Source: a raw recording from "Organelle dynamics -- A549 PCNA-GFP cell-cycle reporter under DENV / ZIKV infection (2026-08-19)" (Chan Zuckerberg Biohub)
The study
Live A549 human lung adenocarcinoma cells, endogenously tagged with PCNA-GFP, are left uninfected or infected with dengue or Zika virus at MOI 5 (70,000 cells seeded per well) and imaged in 3D on the mantis label-free and light-sheet microscope. Each condition is one well filmed in 25 fields.

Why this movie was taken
It is one field of the dengue well (B3), part of a collection recording the cell cycle and cell appearance under infection; it was not chosen for what it shows. Left panel: PCNA-GFP fluorescence in white, a reporter of S-phase DNA replication foci. Right panel: label-free phase of the same field, one plane. No channel reports which cells are infected. 67 frames, 30 min apart, 5 h to 38 h after infection; virus was added before filming began. 0.227 µm per pixel; no printed clock or scale bar. The fluorescence is a projection that may not span the cells' whole depth, shown with gamma 0.55 and fixed contrast; the brightest parts can saturate. Bleaching, drift and focus are uncorrected. Fields of one well can overlap, so they are not independent replicates.

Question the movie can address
Over 5 to 38 h after dengue virus was added, what happens to the PCNA signal in individual nuclei, and to the cells' division, shape and number?

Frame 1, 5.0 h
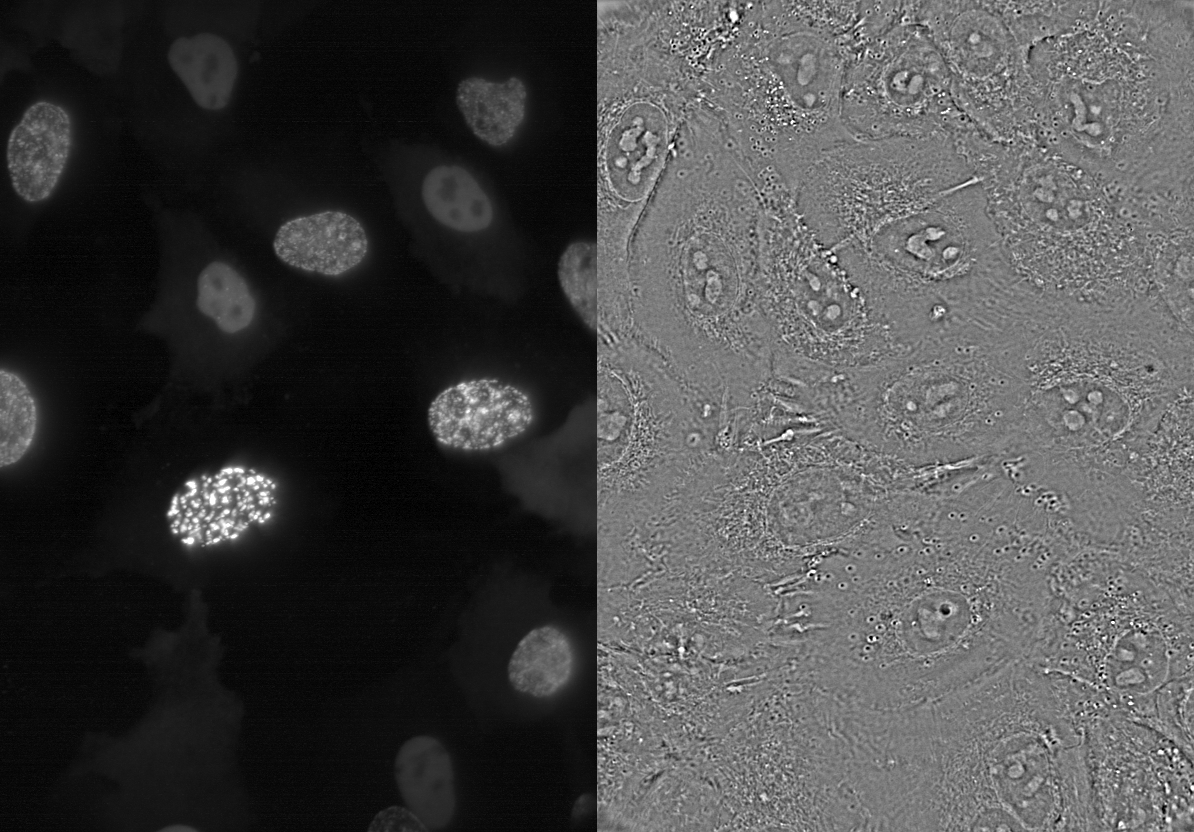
These A549 cells are an unsynchronised, proliferating epithelial monolayer, and the nuclei in this one field sit at different points of the cell cycle. PCNA is the ring-shaped clamp that tethers DNA polymerases to the template. Outside S phase it is mostly spread through the nucleoplasm, and during S phase it gathers at replication sites, so its pattern reports replication as it happens.

Several nuclei hold dim, even PCNA with dark gaps where nucleoli exclude it; these are in G1 or G2, which one frame cannot separate. Others, including the upper central nucleus, carry fine, dense puncta, the pattern known from early S phase. The brightest nucleus has packed its PCNA into large, separate foci, as expected in mid to late S, when clustered heterochromatin replicates.

The phase view shows flat, spread cells with prominent nucleoli and granular cytoplasm around the nuclei, and no rounded mitotic or dying cells are evident. Dengue replicates its RNA on ER-derived membranes in the cytoplasm, so any effect on PCNA would probably be indirect, through stress, checkpoint or innate signalling. At 5 h, nothing here distinguishes infected cells; the test is whether these nuclei finish S phase and divide.

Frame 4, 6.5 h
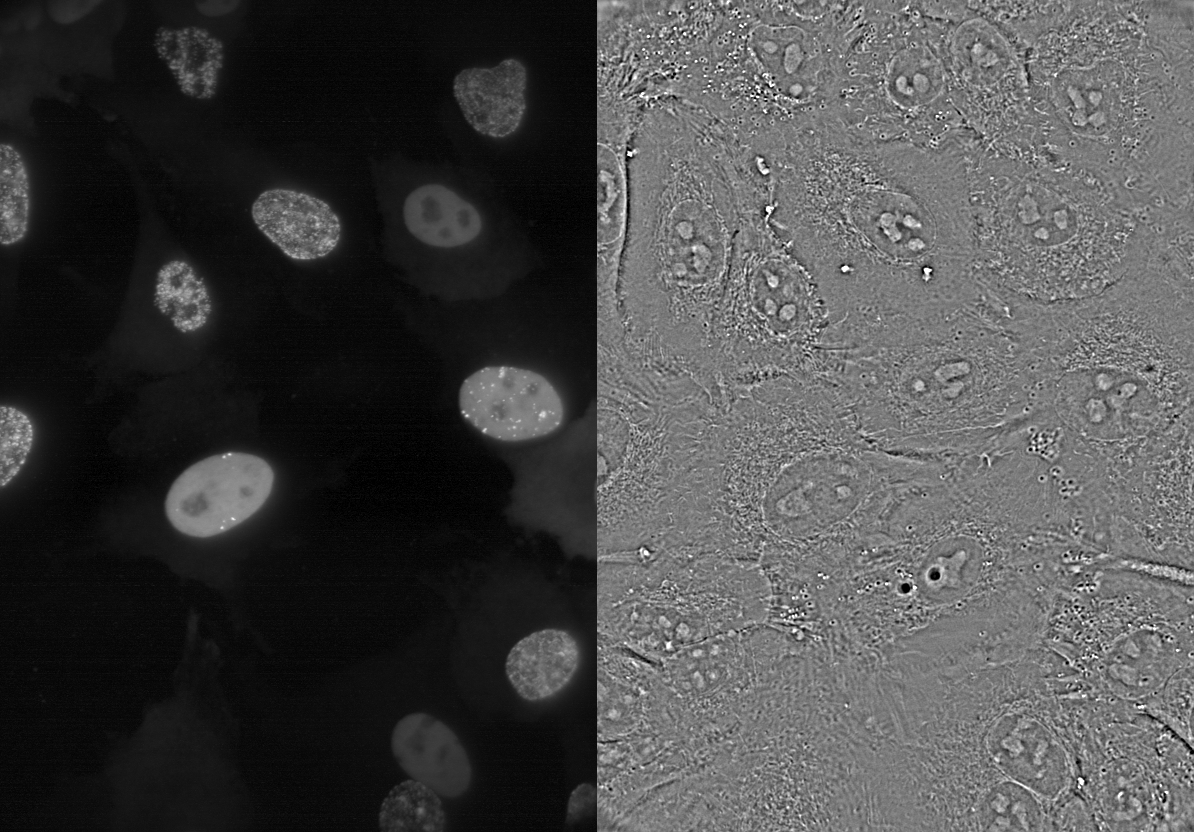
Cells are crossing both boundaries of S phase, so replication still starts and finishes at this stage of exposure. The nucleus with the largest foci loses almost all of them between 5.5 and 6.0 h, leaving bright, even PCNA and a few peripheral spots that dwindle by 6.5 h. Its neighbour to the right coarsens its foci first, then makes the same switch between 6.0 and 6.5 h. Both have probably entered G2 or are completing their last replication. In other work, the ATAD5 complex unloads PCNA once Okazaki fragments are ligated, which would return clamps to the nucleoplasm.

Two dim, even nuclei go the opposite way: the small left-central one gains puncta by 5.5 h, the upper-left one by 6.0 h, and both sharpen. Origin firing and clamp loading probably drive this, so these two were in G1. Another dim nucleus stays even. No division is visible, and infection status remains unknown.

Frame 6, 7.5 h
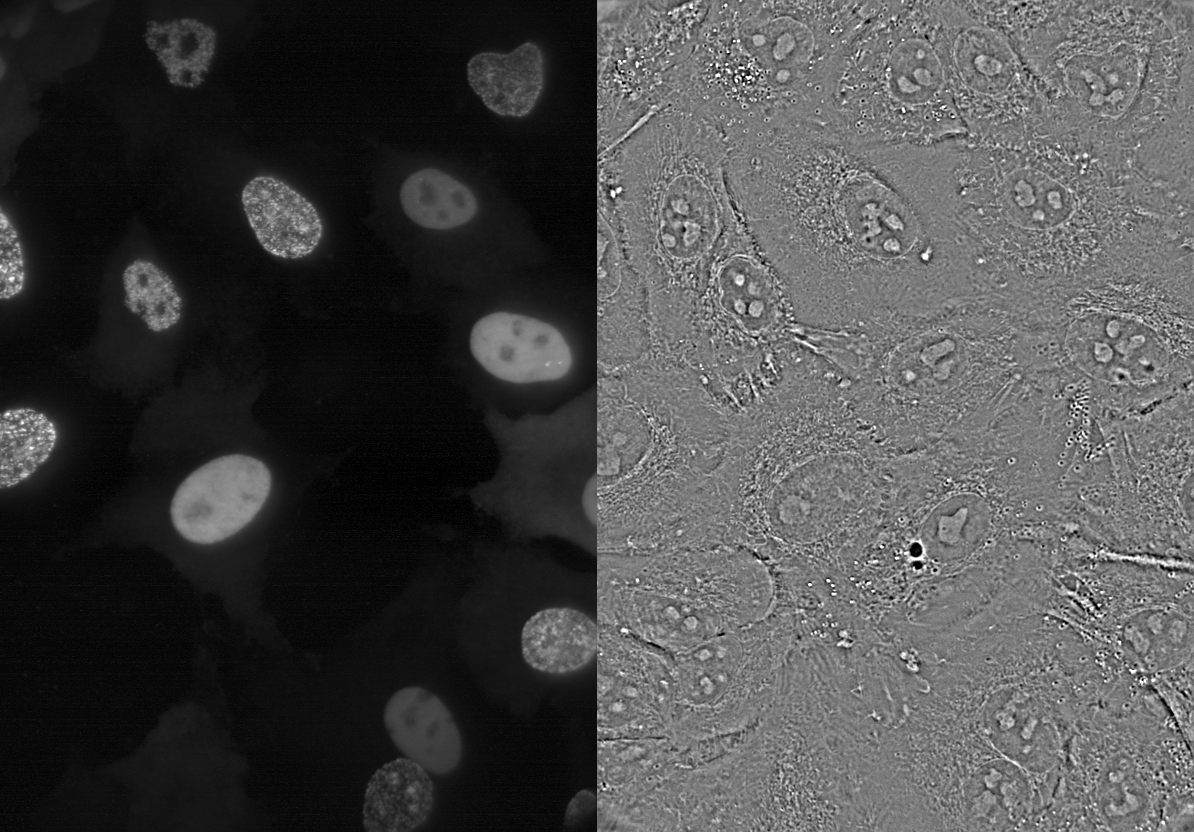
The two bright nuclei finish clearing PCNA from their last replication sites, so both are now probably in G2. The lower one drops from a few peripheral foci to one at 7.0 h and none at 7.5 h; its right-hand neighbour keeps only two or three near one edge. The end of S phase is therefore uneven: most foci vanish within one frame interval, while a few late-replicating regions take about another hour.

In the lower nucleus, the nucleolar gaps in PCNA also fade by 7.5 h, and its nucleoli become less distinct in phase. This could be nucleolar disassembly ahead of mitosis, but a focus shift could look similar.

The upper central nucleus resolves its fine puncta into more separate foci, consistent with progress through S phase. The two recent S-phase entrants keep their puncta, and the dim nucleus above the right-hand bright one stays even. The small left-central cell migrates leftward, probably leaving retraction fibres behind it. No cell divides.

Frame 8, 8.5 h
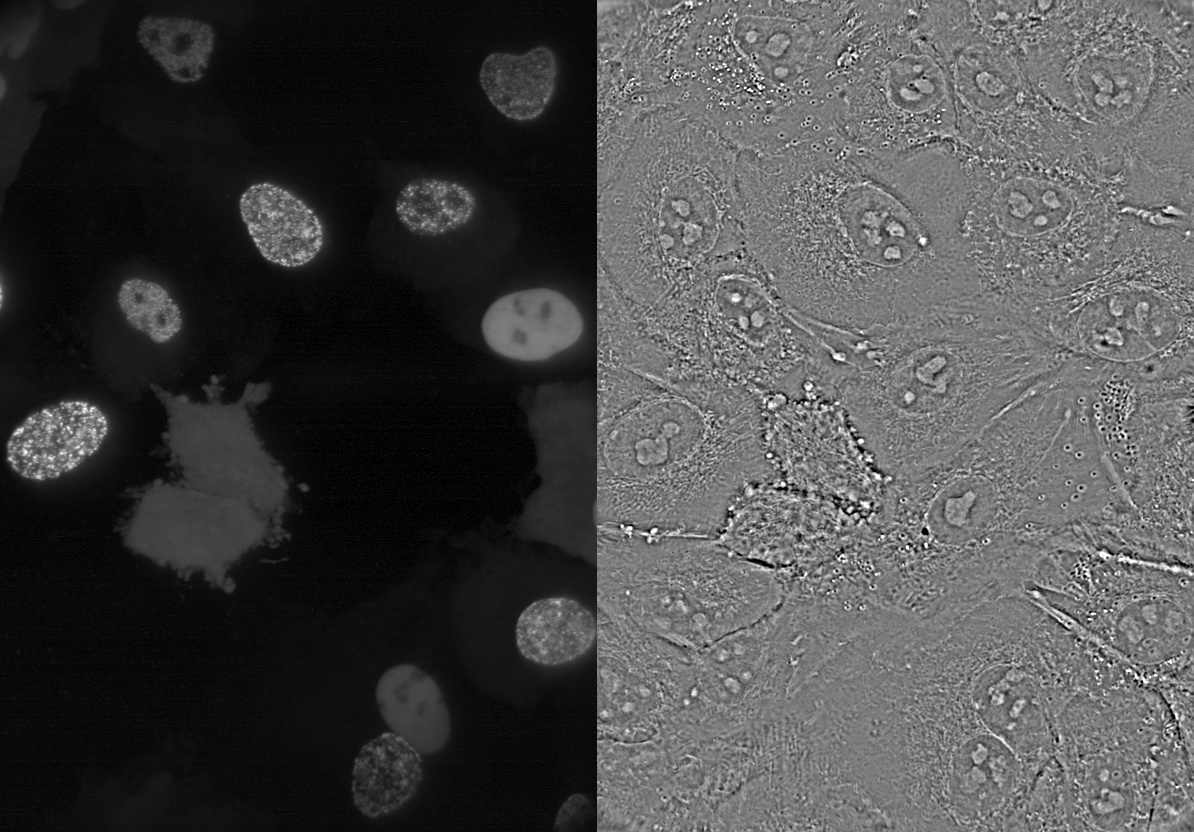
The lower bright cell goes through mitosis, so passage from S phase to division still works in this cell 8 h after dengue was added. At 8.0 h it has rounded up on retraction fibres, and its PCNA, no longer held by a nuclear envelope, is diluted through the whole cell. A faint dark band across it is probably the aligned chromosomes excluding PCNA. By 8.5 h two daughters lie side by side, respreading with blebbed edges. Their PCNA is still cell-wide, so nuclear import has not visibly resumed. This supports nucleolar disassembly at 7.5 h, and G2 was short: about 1 h from the last visible focus to rounding.

The dim nucleus above the right-hand bright one stays even at 8.0 h and is full of puncta by 8.5 h, so it was in G1 and has begun replicating. The right-hand bright nucleus clears its last foci only by 8.5 h, so my G2 call for it was slightly early. Infection status remains unknown.

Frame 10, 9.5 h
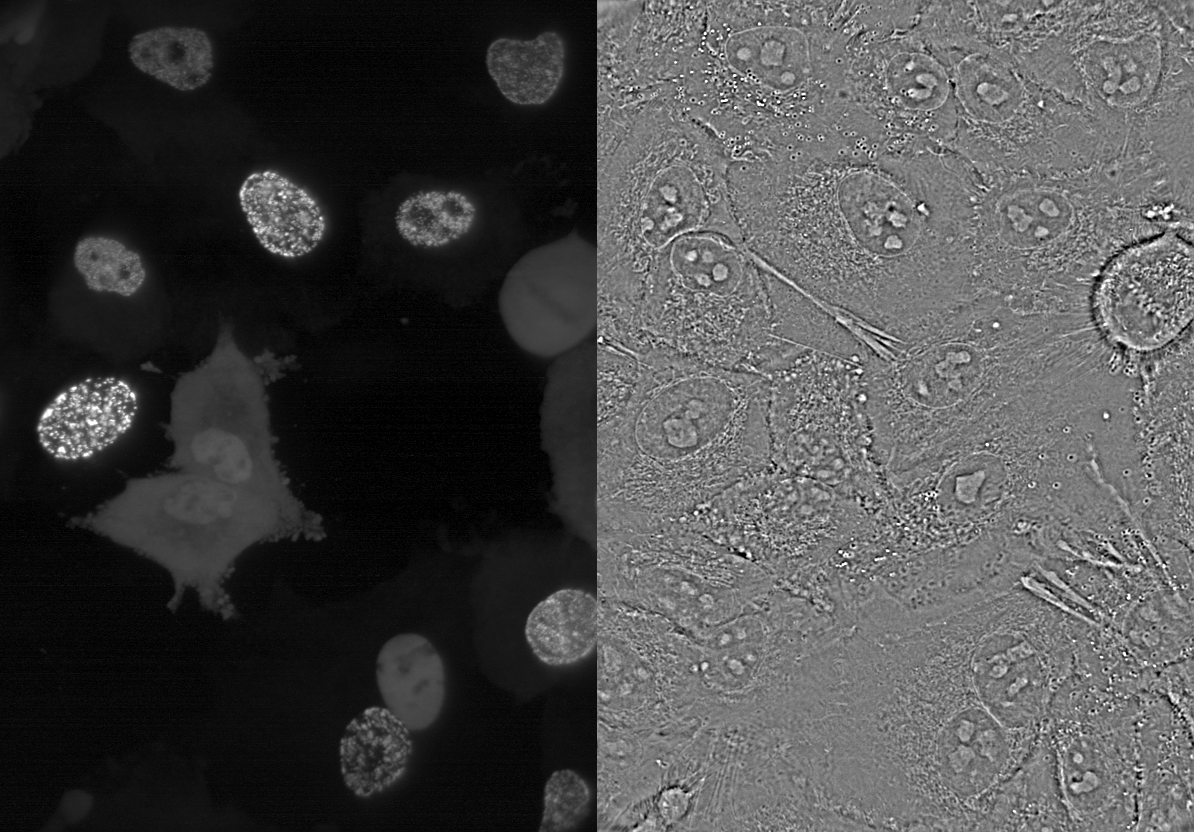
The right-hand bright cell enters mitosis, the second cell here to go from S phase through G2 to rounding after dengue was added. At 9.0 h its PCNA is still nuclear, with fading nucleolar gaps. By 9.5 h the cell is round and PCNA fills it, so the nuclear envelope has broken down. A faint central band is probably chromosomes at the metaphase plate. Its G2 took about 1 h or less after the last visible focus.

The two daughters rebuild nuclei near their shared border. PCNA is slightly enriched there at 9.0 h and more clearly at 9.5 h, implying that sealed envelopes are importing it again, although much remains cytoplasmic. Neither has replication foci, as expected for early G1, and both keep spreading.

The left-edge S-phase nucleus gathers PCNA into larger, brighter foci, and the upper central one follows, so both advance through S. The migrating left-central nucleus loses punctum contrast, which could be focus or flattening rather than stalled replication. Infection status remains unknown.

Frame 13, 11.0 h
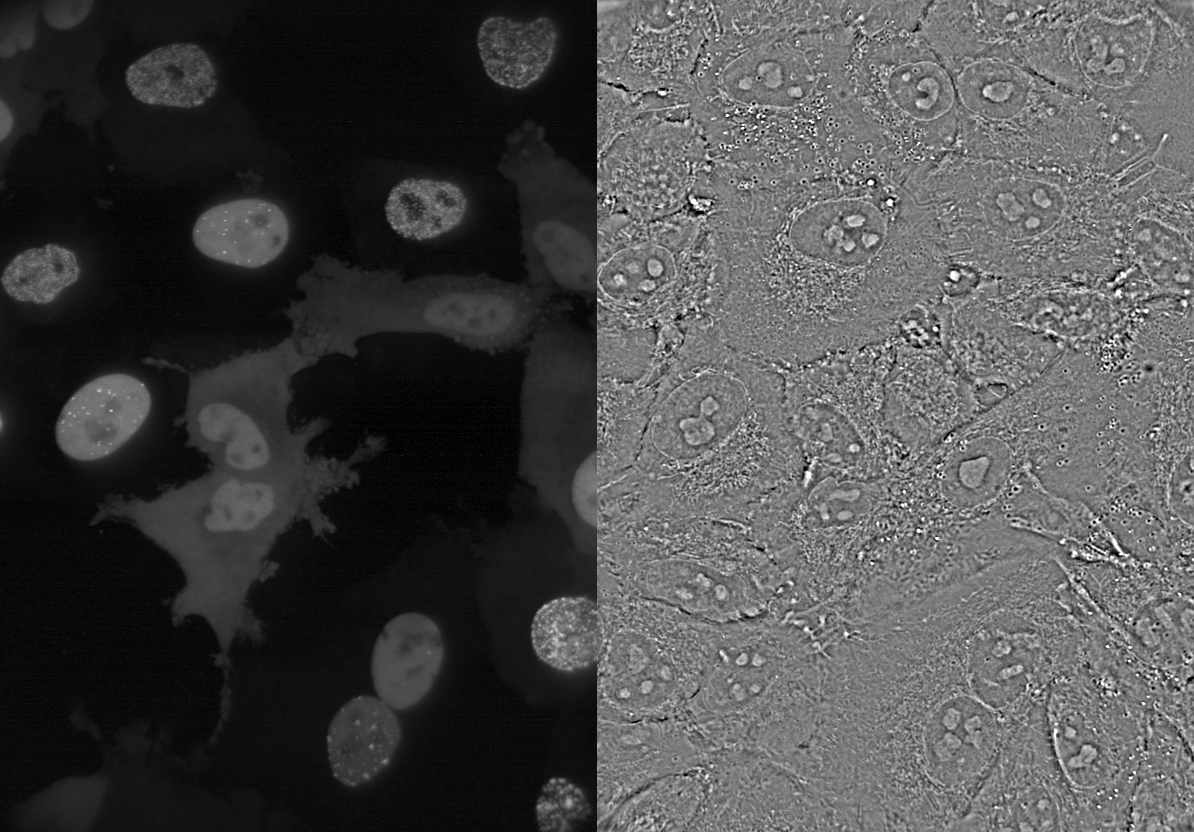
Three nuclei approach the end of S phase almost together. In the left-edge and upper central nuclei, PCNA concentrates into large foci until the nucleoplasm between them is nearly dark at 10.5 h. By 11.0 h both have bright, even PCNA with only tiny spots, so most clamps were probably released within 30 min as late replication finished. The lower nucleus of the bottom pair also loses most foci. The upper central nucleus was already replicating at 5 h, so its S phase exceeded 5.5 h.

The right-hand mitotic cell divides by 10.0 h; its daughters respread, with PCNA re-entering their nuclei by 10.5 h. The earlier daughters show clearer nucleolar gaps but retain much cytoplasmic PCNA.

At 10.5 h, phase shows two more rounded cells with plate-like chromosomes but no detectable PCNA-GFP; the central one appears to have divided by 11.0 h. PCNA therefore undercounts division here. Sharp puncta in the migrating nucleus argue against stalled replication.

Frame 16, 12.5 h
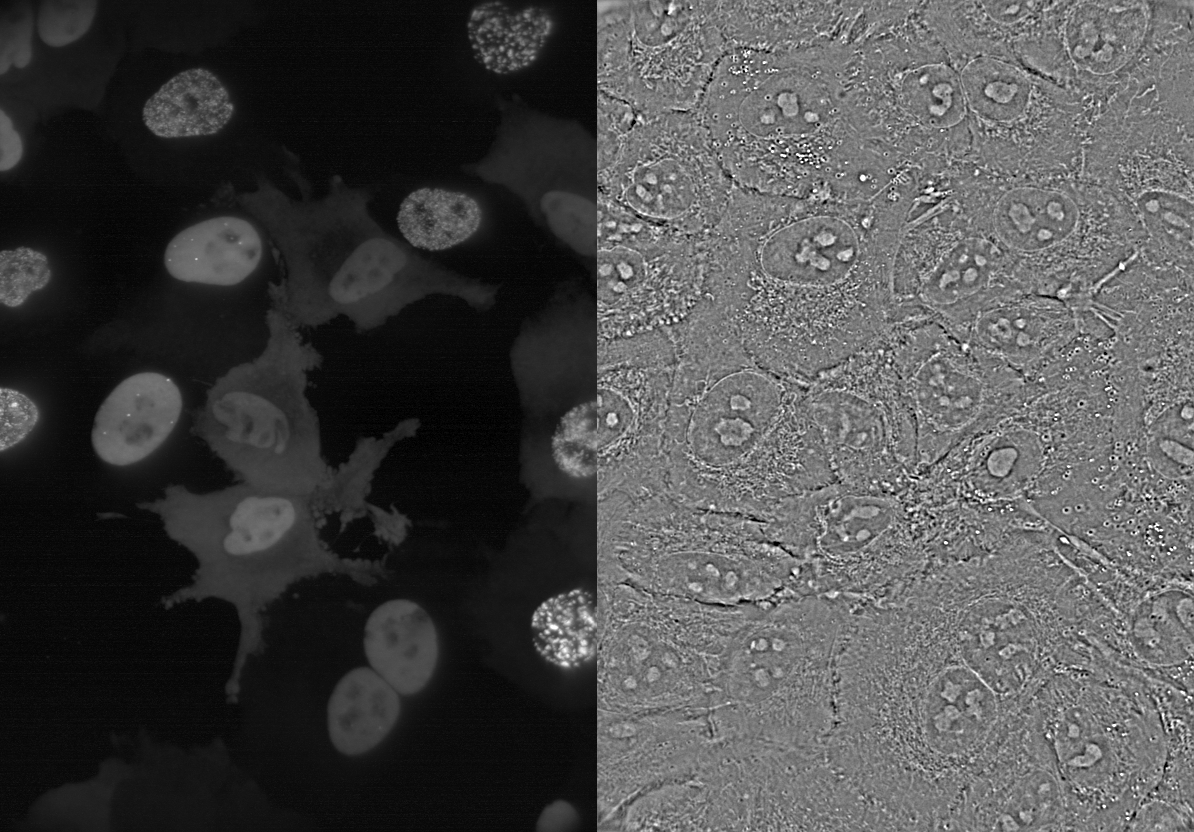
The late end of replication proves slow in two nuclei: the former left-edge nucleus, now left-central, and the upper central one lose PCNA spots gradually from 11.0 h, yet each still holds a few at 12.5 h. Clamps probably remain on the last late-replicating sites, so they are not clearly in G2. This tail exceeds the hour I estimated earlier. The lower nucleus of the bottom pair clears its foci by 11.5 h, so it has probably entered G2. The upper-right corner nucleus resolves fine puncta into larger, separate foci, and the lower-right one brightens its foci, so S phase still advances. The small migrating nucleus, now at the left edge, keeps its puncta 7 h after entering S phase, and the nucleus that entered at 8.5 h stays finely punctate.

The first-born daughters show no foci and keep cytoplasmic PCNA about 4 h after division. At 12.5 h the upper one's nucleus abruptly looks folded, with weaker nuclear enrichment than its sister. Flattening or squeezing could do this; a nuclear envelope leak is possible but unproven.

The PCNA-dark central daughters regain clear nucleoli, supporting completed division there. A right-hand daughter spreads and migrates toward the upper central cell. No PCNA-positive cell divides.

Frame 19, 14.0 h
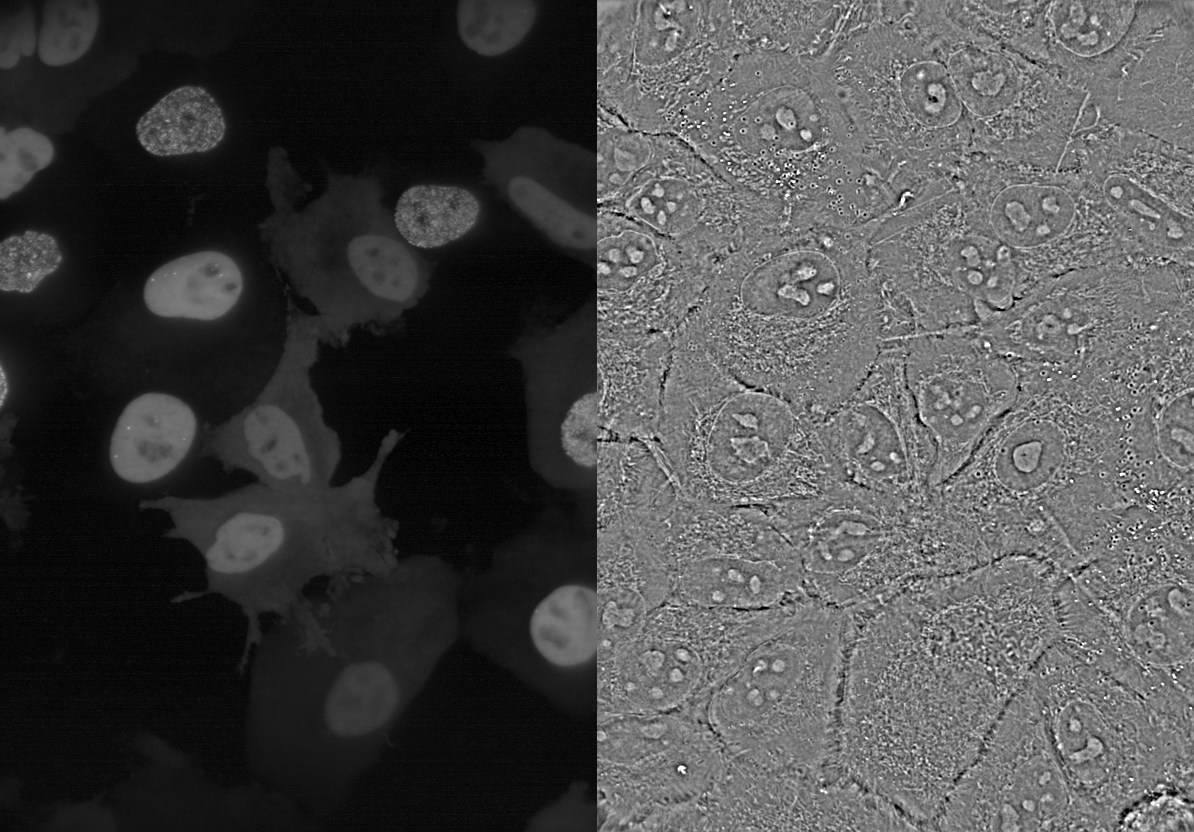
The bottom pair of nuclei begins mitosis within what looks like one cell, with the upper nucleus ahead. Until 13.5 h both hold even PCNA. By 14.0 h the upper nucleus has gone and PCNA fills a single, large, still-flat cell, while the lower nucleus keeps a clearly bounded, though dimmer, PCNA compartment with nucleolar gaps. The phase view shows neither nuclear outline nor clear nucleoli, and the cell edge has sharpened, perhaps as it starts to retract. The upper envelope has therefore probably broken down first, and the lower one still confines PCNA. This fits a binucleate cell sharing one mitotic trigger imperfectly; envelope rupture or early death remains possible until it rounds or divides.

Two more nuclei finish S phase: the upper-right corner and lower-right ones keep large foci at 13.0 h, then hold even PCNA at 13.5 h. In contrast, the left-central and upper central nuclei still carry tiny spots about 3 h after their bulk foci vanished, perhaps residual replication or repair.

The folded daughter nucleus smooths and regains PCNA enrichment, which favours reversible deformation over a lasting leak. Infection status remains unknown.

